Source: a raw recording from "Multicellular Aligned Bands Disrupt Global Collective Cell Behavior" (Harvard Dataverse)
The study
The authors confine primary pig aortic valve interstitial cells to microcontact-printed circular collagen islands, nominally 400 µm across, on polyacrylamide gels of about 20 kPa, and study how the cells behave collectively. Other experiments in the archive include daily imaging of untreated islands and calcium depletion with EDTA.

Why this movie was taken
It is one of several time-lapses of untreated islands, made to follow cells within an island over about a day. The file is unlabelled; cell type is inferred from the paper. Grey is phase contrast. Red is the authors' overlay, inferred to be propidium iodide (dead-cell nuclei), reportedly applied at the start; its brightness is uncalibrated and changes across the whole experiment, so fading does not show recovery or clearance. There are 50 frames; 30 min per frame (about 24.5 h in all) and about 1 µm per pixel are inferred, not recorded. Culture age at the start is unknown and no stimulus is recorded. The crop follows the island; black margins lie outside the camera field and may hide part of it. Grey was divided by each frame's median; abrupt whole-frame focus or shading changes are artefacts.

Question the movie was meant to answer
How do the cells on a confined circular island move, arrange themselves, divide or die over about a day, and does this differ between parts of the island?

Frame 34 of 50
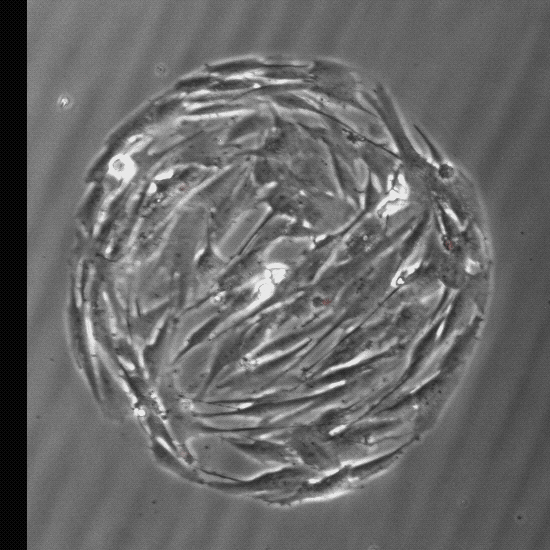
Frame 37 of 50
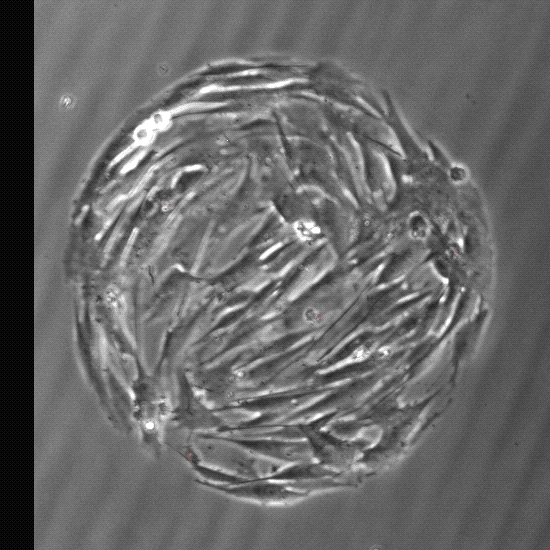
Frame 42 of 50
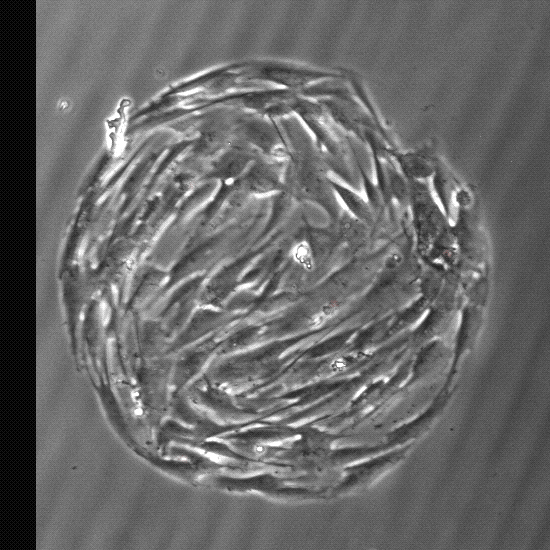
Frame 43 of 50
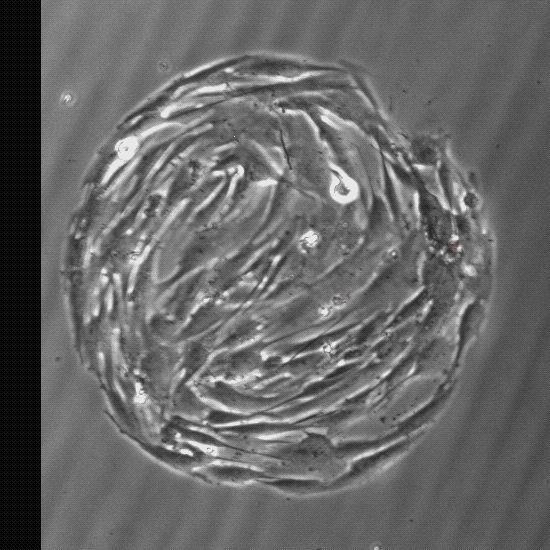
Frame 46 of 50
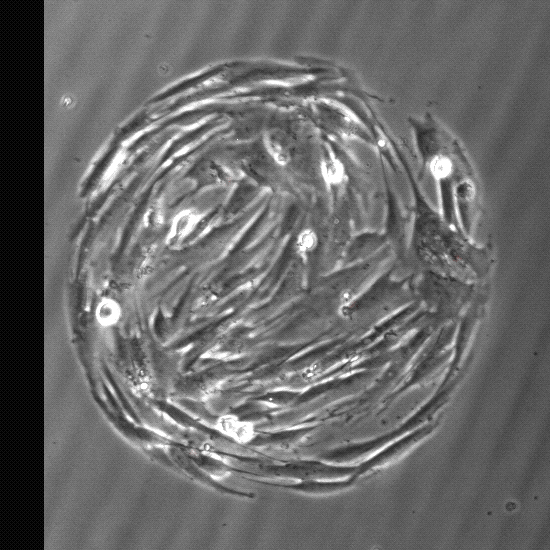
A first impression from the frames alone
Adjacent circumferential lanes move in opposite directions. Notes 12 and 14 measured the outermost cells edging counterclockwise, or nearly still, while cells just inside moved clockwise. The sheets add partial support. In the upper-left interior a dark granular body with faint propidium iodide shifts up and to the right, the clockwise sense there, by roughly 30 µm relative to gel debris between about frames 36 and 47, then partly sinks back. One disc turning, or simple friction with the rim, would not give this. Inference: edge cells keep a direction set by the boundary, while inner cells form a lane that rolls or pushes back against them, like antiparallel streams in spindle-cell nematics.

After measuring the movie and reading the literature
Edge cells stream one way, neighbours sometimes oppose
On four of four round islands of pig heart-valve cells the outermost cells streamed counterclockwise on average (as displayed), and in one stretch of one island the cells just inside ran the other way for about four hours, but no more often or faster than chance meeting of independently moving edge and inner cells would give.

Elongated cells at the border of an adhesive island cannot leave it and tend to slide along it. Whether inner neighbours follow, ignore or oppose them shows how strongly the tissue is coupled.

The test that mattered most for the reader's interpretation came out against it. If inner cells roll or push back against the edge, opposition should exceed that between edge motion and inner motion shifted in time and angle. It did not in any of five recordings from four islands (p 0.22-0.68), nor was the strongest case unusual (p 0.47-0.65). Tests of cause, namely handedness with known mirroring, several donors, and actin perturbation, cannot be run here.

The observation itself is real in one sector of one island. After registration on gel debris, the upper left in frames 37-46 moved about -7 um per frame (counterclockwise as displayed) to 19 um depth, and +1.5 to +3.0 at 35-51 um. A second method gave the same signs at less than half the speed, so the speeds are uncertain. Signs survive masking of bright cells and synthetic controls. Straightened strips show live cell tips advancing clockwise. Drift or rotation cannot produce opposite signs at two depths of one sector. Averaging does matter: around the whole ring the late inner motion nearly cancels (+0.23), and picking this sector makes opposition look more general than it is.

Several details change. The edge is the fastest lane, not nearly still. The inner reversal starts about frame 39. It is weak on the left, insignificant at 195-225 degrees, and there deeper cells on the left turn counterclockwise again. The faint-red body moved about 65 um clockwise and fell back, but it lies too deep to test the adjacent lane.

The repeatable feature is the edge stream: counterclockwise on average in four of four islands, in 24/24 late main intervals and 94, 92 and 76 per cent of intervals elsewhere, with speed at 35 um depth about a third of the edge value or less. Exceptions exist: a few sectors average clockwise, and 12-1 began clockwise.

So I read a thin edge stream beside a largely independent interior, which usually drifts weakly the same way and sometimes, by chance, opposes it. Intrinsic left-right bias is a plausible, untested cause; four equal signs are not significant (p=0.125), and mirroring is unknown. Overlapping layers remain possible.

The source paper could not be opened. The nearest paper opened, PMC10942803, describes counterclockwise boundary movement of myoblasts. New here are the cell type, the depth profile and the chance-level counterflow.

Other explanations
1) Stage drift, crop motion or rotation: seen against, opposite signs within one debris-registered sector. <2%.
2) Bright rounded or dead bodies: seen against, signs survive masking and live tips move clockwise. <5%.
3) Tracking alias among parallel cells at 30 min gaps: against, synthetic shear and reversal pass, continuous kymograph streaks, a second method agrees in sign. For: speeds differ more than twofold between methods. 5%.
4) Friction drag from the edge: cannot reverse sign in frames 39-47, but fits the usual same-sense interior (13 same against 3 opposite of 114 windows). Part of the general picture.
5) Inner counter-lane driven by the edge (flux recirculation, active-nematic counter-roll, push-back): predicts excess opposition or negative correlation; neither found. 8%. The scan has limited power with four islands.
6) A local defect, gap or division triggering the upper-left event: compatible with its place and start, untested. 50% as trigger, within the best explanation.
7) Two overlapping cell layers: not excluded by phase contrast, untested. 15%.

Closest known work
Nearest opened: PMC10942803. Mouse myoblasts on ring micropatterns show counterclockwise alignment, and the authors describe leftward movement at boundaries producing counterclockwise multicellular rotation. Same: boundary-guided mesenchymal cells and displayed sense. Differs: cell type, ring, no opposing lanes in the passages read. Left as new: depth-resolved edge stream in four discs of valve cells, and evidence that neighbouring counterflow is at chance level.
PMC9120158 (opened): antiparallel streams 100-150 um wide in endothelial sheets on grooves. Same: aligned neighbouring streams run oppositely. Differs: periodic, wide, lasting, unconfined.
PMC8854302 (opened): simulated edge currents in discs, direction set by symmetry breaking. Same: rim current. Differs: model; no counter-lane in passages read.
PMC5891590 (opened): review of left-right bias on micropatterns; background.
PMC10019763 (opened): crisscross myoblast bilayers, 12-15 um/h; bears on the layering rival.
PMC6071846 (spontaneous shear flow in confined cellular nematics): not open, known only as a citation. Chiral edge currents in HT1080 monolayers: recalled from memory, not found, a lead only.

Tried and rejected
Whole-frame phase correlation was captured by pixel steps and the focus change, so debris was used. Automatic island masks failed for 6-2; hand-fitted ellipses were used. Debris matching was poor in 6-2 and 12-1 (minimum 0.44 and 0.40), so those keep the authors' crop: ring means cancel translation, local windows do not. Frames 1-25 of the main movie are out of focus and unregistered. Whole-ring counter-rotation rejected: late inner ring mean only +0.23. The far-pair null failed and was replaced by shifted inner series. Window counts vary with grid and threshold: 8-interval blocks gave 2 opposite in the late main movie, the 9-interval fixed grid gave 0, the sliding scan 21 of 192 overlapping windows. Adherence to the named event therefore rests on the targeted test.

